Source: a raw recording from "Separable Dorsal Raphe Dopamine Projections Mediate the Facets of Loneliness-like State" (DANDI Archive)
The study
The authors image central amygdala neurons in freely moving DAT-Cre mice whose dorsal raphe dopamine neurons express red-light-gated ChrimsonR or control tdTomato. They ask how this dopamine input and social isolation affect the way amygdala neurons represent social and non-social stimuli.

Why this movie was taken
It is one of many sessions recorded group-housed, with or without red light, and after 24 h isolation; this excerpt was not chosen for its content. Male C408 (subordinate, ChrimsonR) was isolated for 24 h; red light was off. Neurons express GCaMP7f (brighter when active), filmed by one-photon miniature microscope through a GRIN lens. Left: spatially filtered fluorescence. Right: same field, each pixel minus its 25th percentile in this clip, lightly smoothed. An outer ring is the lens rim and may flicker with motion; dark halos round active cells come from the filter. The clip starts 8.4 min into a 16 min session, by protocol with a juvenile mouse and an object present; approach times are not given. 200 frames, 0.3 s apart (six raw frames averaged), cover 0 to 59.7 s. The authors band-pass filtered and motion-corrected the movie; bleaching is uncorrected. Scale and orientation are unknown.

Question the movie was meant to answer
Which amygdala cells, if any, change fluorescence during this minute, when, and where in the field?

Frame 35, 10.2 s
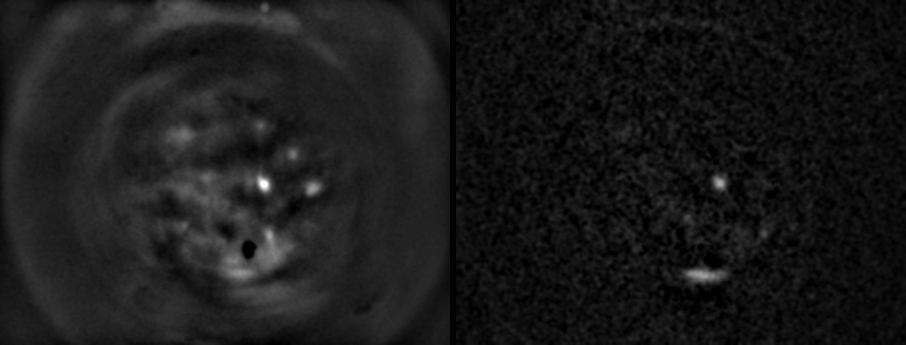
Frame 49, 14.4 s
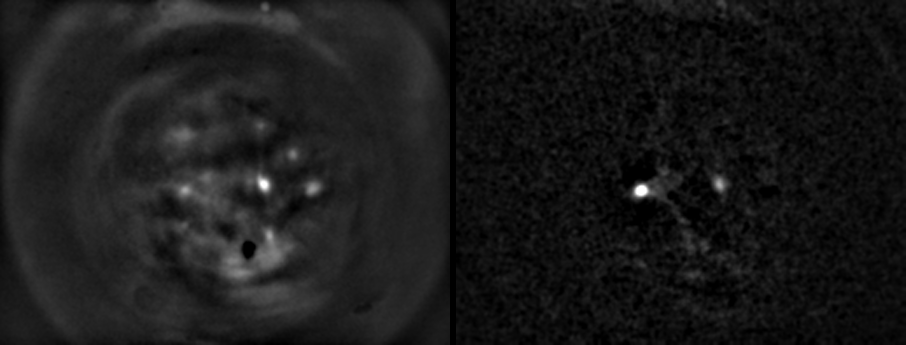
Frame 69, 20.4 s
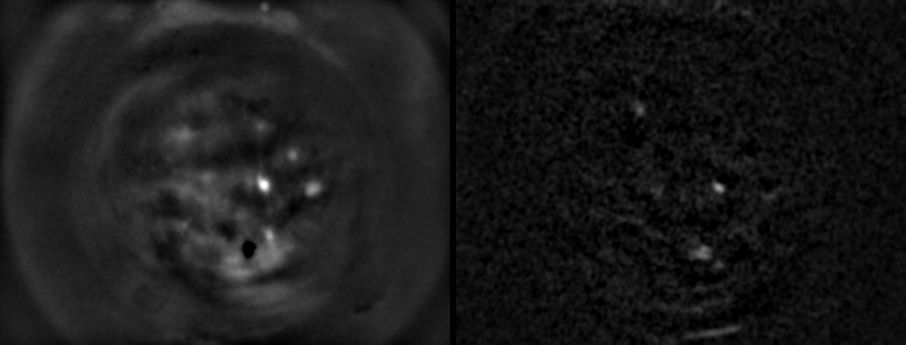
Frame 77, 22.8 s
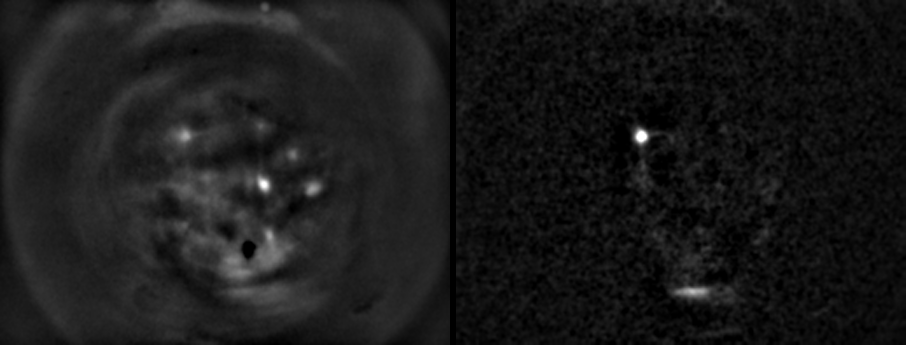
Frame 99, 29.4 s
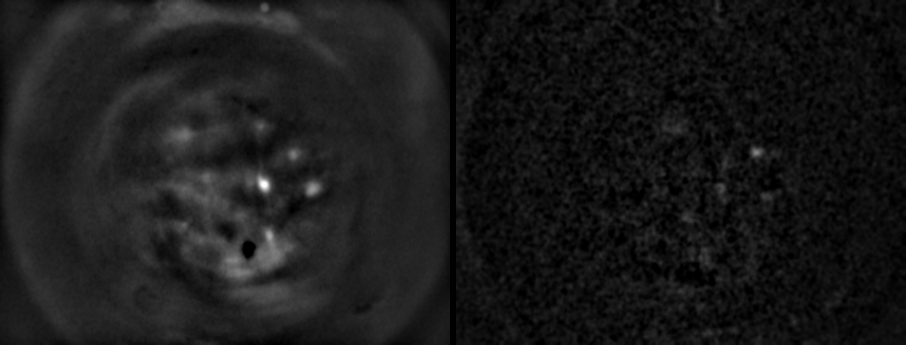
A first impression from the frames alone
A recurring hotspot on the second far-side neuron's strand lights with its bursts and also without them. The weak spot at 10.2 to 11.7 s and the spot at the strand's end at 30.6 s sit at the same place. At 14.4 s the strand passes through or beside it, and it is faintly visible again at 27.0 and 29.4 s. The notes treat these as separate weak spots, and they describe a strand-joined spot at 55.2 s that may be the same one. At 11.7 and 27.0 s the far-side soma is quiet, and the notes have the spot rising at 30.0 s before the soma. Inference: it is either a separate neuron crossed or contacted by the process, or a local dendritic calcium site active without somatic firing. The second reading would be notable in vivo, but one-photon data cannot separate them.

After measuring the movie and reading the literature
Spot on a neuron's strand is probably another cell
A small flickering spot beside one neuron's glowing process really does recur at a fixed place, but it clearly brightened at only 1 of 13 counted bursts of that neuron in three sessions, and had begun to brighten before that one, so it is more likely a different cell, or a piece of one, seen along the same line of sight.

The question is whether a spot near one central amygdala neuron's process is part of that neuron, locally active, or another cell.

What counts against the first reading: the spot clearly rises at 1 of 4 soma bursts in this minute, and at 1 of 13 counted onsets across three sessions of the same mouse; 11 show nothing and 1 is marginal. The 55.2 s spot is a different place, 24 display pixels away. Tests that would decide the matter, the unfiltered 20 Hz recording over 16 minutes and sparse two-photon imaging, could not be run.

What is seen: the spot is real and fixed to about one raw pixel at 10-12 s, 27 s and 29-32 s. It appears in the unsubtracted panel and is not movement. Both clear episodes begin with the soma silent, the second about four seconds before the soma fires at 30.3 s. The first reader was right about these. At 14.4 s the neuron's strand is lit without the spot, and its ridge passes about 4 pixels to the side. In the other two sessions the strand again lights with the neuron and runs near the mapped position, so the strand is a repeatable structure. A weak soma-quiet spot appears there in one session, but 2.1% of control positions do as well, so that is only suggestive.

What goes the other way: the largest spot event overlaps a burst; the spot was already raised before 2 of 4 bursts and stayed raised through the 35.1 s burst; correlation is better with the spot leading; and the spot lies within about its own width of the strand. A site driven by synaptic input would not need to follow bursts. These observations keep the dendritic reading open, at about 10-12%.

The explanation I commit to, a separate cell or part of one overlapping in projection (about 77%), is inference. Crowding makes it cheap: about half of straight rays from this soma into the field pass within 4 pixels of some unit at that distance. One-photon projection through depth is itself what could create such a line-up; spatial filtering could sharpen it, and averaging six raw frames hides timing finer than 0.3 s. A one-minute excerpt leaves very few events.

All this concerns one spot and one neuron in one mouse. The source paper analyses demixed cells and, in the passages read, does not discuss dendrites. The nearest paper opened, PMC5871355, already describes overlapping sources in such recordings; local dendritic events are known from two-photon work elsewhere (PMC6428725). Nothing of general interest is left as new.

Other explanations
Local dendritic calcium site of the far-side neuron, about 12%. For: near the strand in three sessions; largest event overlaps a burst; raised before 2 of 4 bursts here. Against: no clear rise at 12 of 13 onsets (1 of these marginal), strand lit at 14.4 s without it, ridge 4 px aside. A purely subthreshold, input-driven site would not need to follow bursts, so this is weakened, not excluded.
Process or varicosity of a third cell crossing there, about 9% as a distinct alternative. For: small size and downward streak. Against: no parent soma identified.
Artefact, about 2%. The spatial filter shapes the halo and could sharpen a diffuse source, and six-frame averaging hides sub-0.3 s order. Motion and percentile subtraction are excluded by the shifts and the left panel.

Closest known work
Nearest: PMC5871355 (opened), CNMF-E for microendoscopy. Same: overlapping neurons and strong background in one-photon endoscopic data need demixing, and dendrite segments can pass through the focal plane. Differs: a method, not this cell. Nothing of general interest is left as new on my explanation.
For the rival: PMC6428725 (opened), two-photon of awake CA1 interneurons; same: small local dendritic transients without somatic ones; differs: traced dendrites, hippocampus.
PMC6821494 (opened): motor cortex pyramidal dendrites; independent dendritic events are rare.
PMC9640570 (opened): dendritic hot spots in PV interneurons in vivo, tied to ripples.
PMC6974354 (opened): layer 5 soma-dendrite coupling; warns that overlapping dendrites and movement can mimic local signals.
PMC4166350 (abstract only): dendritic plateaus in amygdala spiny neurons.

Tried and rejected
Corrected after review: the earlier wording that the spot was 'dark' at 12 of 13 bursts was too strong, since it was still raised during the 35.1 s burst; only the absence of a clear rise is claimed. The 13 onsets are threshold crossings; further steps inside bursts (for example rec_16122119 frames 54, 93, 134, 165) were not counted.
Image-based registration of rec_16122119 failed (r 0.42); matching active units gave about 2.8 px rms over 17-21 matched of 41-42 units, so I repeated the burst test over 4 px. With it, no onset but 30.3 s in this clip exceeded the 95th percentile, except frame 79 of rec_16122119 (1.47 against 1.25).
A 6 px search in rec_16122118 picked up the neighbour at (238, 216). Seed-correlation maps were noisy. Strand ridge offsets in the other sessions (about 1-6 px where it could be traced) are within registration error. The soma is clipped at 14 raw units in the right panel; the left panel is less compressed and agrees.

